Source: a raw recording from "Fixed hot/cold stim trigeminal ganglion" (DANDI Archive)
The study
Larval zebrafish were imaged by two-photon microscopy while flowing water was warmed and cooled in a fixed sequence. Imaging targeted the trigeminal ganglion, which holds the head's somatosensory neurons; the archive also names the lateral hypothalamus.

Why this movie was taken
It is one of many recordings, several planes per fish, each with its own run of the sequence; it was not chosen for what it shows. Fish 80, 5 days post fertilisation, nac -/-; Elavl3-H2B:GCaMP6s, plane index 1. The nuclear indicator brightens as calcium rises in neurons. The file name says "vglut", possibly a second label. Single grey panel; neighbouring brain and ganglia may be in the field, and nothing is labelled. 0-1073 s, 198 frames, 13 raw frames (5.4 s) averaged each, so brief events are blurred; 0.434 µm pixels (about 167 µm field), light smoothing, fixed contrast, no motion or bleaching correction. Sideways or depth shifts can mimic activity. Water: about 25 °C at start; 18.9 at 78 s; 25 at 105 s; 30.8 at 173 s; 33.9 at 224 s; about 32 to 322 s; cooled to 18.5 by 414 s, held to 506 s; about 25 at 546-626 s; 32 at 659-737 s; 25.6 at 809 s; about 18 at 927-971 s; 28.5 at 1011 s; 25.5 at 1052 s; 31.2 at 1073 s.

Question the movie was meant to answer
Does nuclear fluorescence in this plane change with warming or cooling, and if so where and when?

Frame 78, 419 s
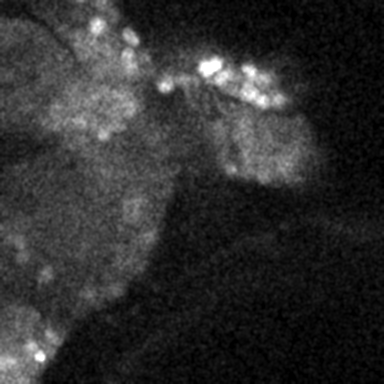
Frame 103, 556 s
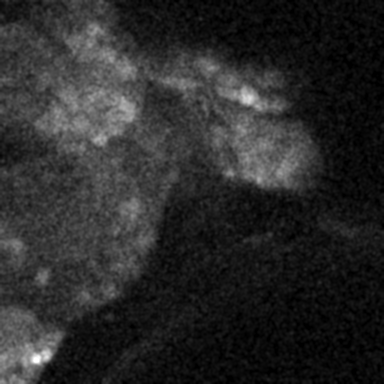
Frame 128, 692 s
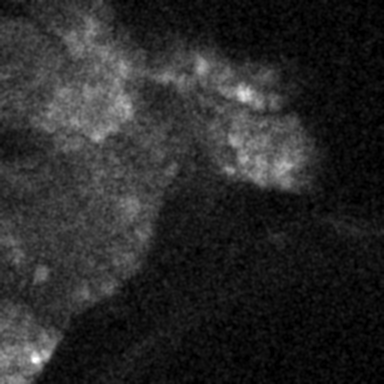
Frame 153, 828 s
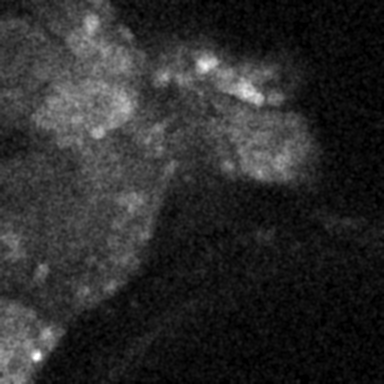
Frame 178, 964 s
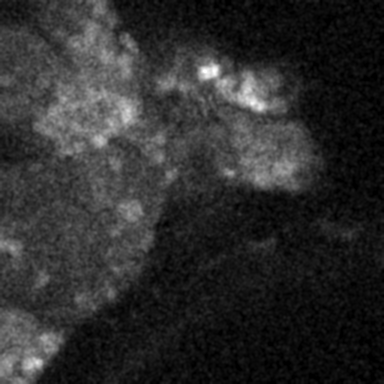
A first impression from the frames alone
The chain's cold response steps up in the same frames as a lobe burst. Seen: in both long coolings the chain's signal jumps while the lobe bursts (365-370 s near 24 °C; 888 s near 22 °C), then the chain stays bright after the lobe falls silent. Head movement was small both times. Inference: a shared event may push cooling-sensitised neurons over threshold, or strong cooling may trigger a movement that drives the lobe. Two coincidences could be chance, and lobe bursts at 163 and 784 s produced no clear chain step.

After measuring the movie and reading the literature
Cold-sensing cells step up during neighbouring ganglion bursts
In one zebrafish larva, some head neurons that respond to cold jumped in brightness during brief bursts of a neighbouring cell cluster, and in the two long coolings of the main recording all the cells that jumped stayed bright for at least tens of seconds; this has not been shown to hold in other fish.

What is untested comes first: onset order at raw rate, behaviour, skin temperature and a tap during cooling could not be run, and the effect was not significant outside one fish.

Trigeminal cold cells would be expected to follow water temperature. In fish 80 the chain, probably trigeminal, does brighten on cooling, but in both long coolings its largest jumps come with a burst in the neighbouring lobe. The lobe mean rises from 0.251 to 0.405 and from 0.252 to 0.490; the chain from 0.287 to 0.347 and from 0.250 to 0.342. Three of 8 cold cells step in the first event and 5 of 8 in the second, and all keep over half the rise 4-8 frames later, while lobe cells fall back in one to three frames. Difference maps show single nuclei, and the image moves at most 0.7 px in the step frames. The observed sum at the seven bursts ranks first of 198 circular shifts. The observation is confirmed, though 5 of 15 steps occur without a burst.

In the two planes of fish 80, 6 of 7 bursts below 26 °C had at least one cell stepping beyond its matched range. Over six movies the mean step is 0.150 against 0.009 (n=12, p=0.00005), and it survives removing the two main events. As a group, 28 bursts at 27 °C or above show none (p=0.97), yet 7 of the 28 had a stepping cell, so warmth lowers the effect and does not abolish it. In other fish, five matched bursts give p=0.12, with no event beyond its matched maximum. The joint event in rec_16127473 is striking to the eye but involves 1 of 3 cold cells.

The cause is inference. Bursts coincide with larger image jumps in 6 of 6 movies, which points to movement, but the two main events had small jumps. No counted cell reached half-rise before the lobe (0 of 18; 9 tied, 9 later), which speaks against cold cells causing the event, although 5.4 s averaging hides finer order and one cell began early. Direct excitation, stirring of cold water and efferent input are not separated. Averaging and clipping could sharpen a ramp into a step, but not create the coincidence between separate cells or its persistence.

The nearest paper opened, PMC10423815, shows mechanical responses and unexplained spontaneous transients in these neighbouring ganglia without a temperature stimulus in the passages read. What remains new is the step in cells that also respond to cold, stronger in cool water, in one fish. No source paper was found and the record is silent.

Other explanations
1. Movement stirs colder water onto the skin, a real abrupt cooling. For: steps are favoured in cool or cooling water and need no mechanical sensitivity. Against: 2 of 8 cells step at 618 s with water steady at 25.4 °C. Skin temperature untested. About 25%.
2. Efferent or arousal input to both ganglia. For: PMC10423815 cites dopaminergic fibres to both the lateral line and trigeminal ganglia. Against: nothing measured separates it. About 12%.
3. Cold cells trigger the movement that drives the lobe. Against: 0 of 18 cell-events lead at half-rise. For: averaging and indicator kinetics hide order within 5.4 s; one cell in rec_16127485 began rising at frame 155, one frame early. About 7%.
4. Chance, focus shift or light spread. Against: rank 1 of 198, single-nucleus maps, second plane, outlasting steps. For: only fish 80 is convincing. About 6%.

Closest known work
Nearest: PMC10423815 (passages opened): calcium imaging of anterior lateral line, trigeminal and statoacoustic neurons in larval zebrafish. Same: the trigeminal and anterior lateral line ganglia lie close together, both respond to mechanical stimuli, and strong unexplained spontaneous trigeminal transients occur. Differs: in the passages read, no temperature stimulus. Left as new: burst-linked steps in cells that also respond to cold, larger in cool water, in one fish.
PMC6947483 (passages opened): lateral line efferents copy the motor command and suppress hair cells. Same: motor activity reaches the lateral line. Differs: no trigeminal or cold cells.
PMC12151342 (abstract and reference passages opened): neurons with mixed thermal and motor signals. Differs: no such step in cold-sensitive ganglion cells in the passages read.
PMC7468449 (passages opened): review of cold-sensitive channels; no such step in the passages read.

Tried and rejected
Focus or sideways shift as the cause: rejected. Frame sharpness as a movement measure: uninformative even at 4 px jumps; replaced by image jumps. First cold-cell selection included lobe cells and gave over-strong p values, including for other fish; redone with identified lobe cells removed, except cell 11 in the main movie, and with burst frames left out of selection, after which the other-fish effect was not significant. My earlier wording that warm bursts do not switch cells on was too strong and is withdrawn. Averaging: 13-frame, 5.4 s averaging, display clipping and smoothing can make a fast ramp look like a step and hide order within a frame; they mix neither distant cells nor frames, so they would not create the coincidence or its persistence. No excerpting: the whole run was used. The 26 °C cutoff was chosen after seeing the data; nearby cutoffs agree.

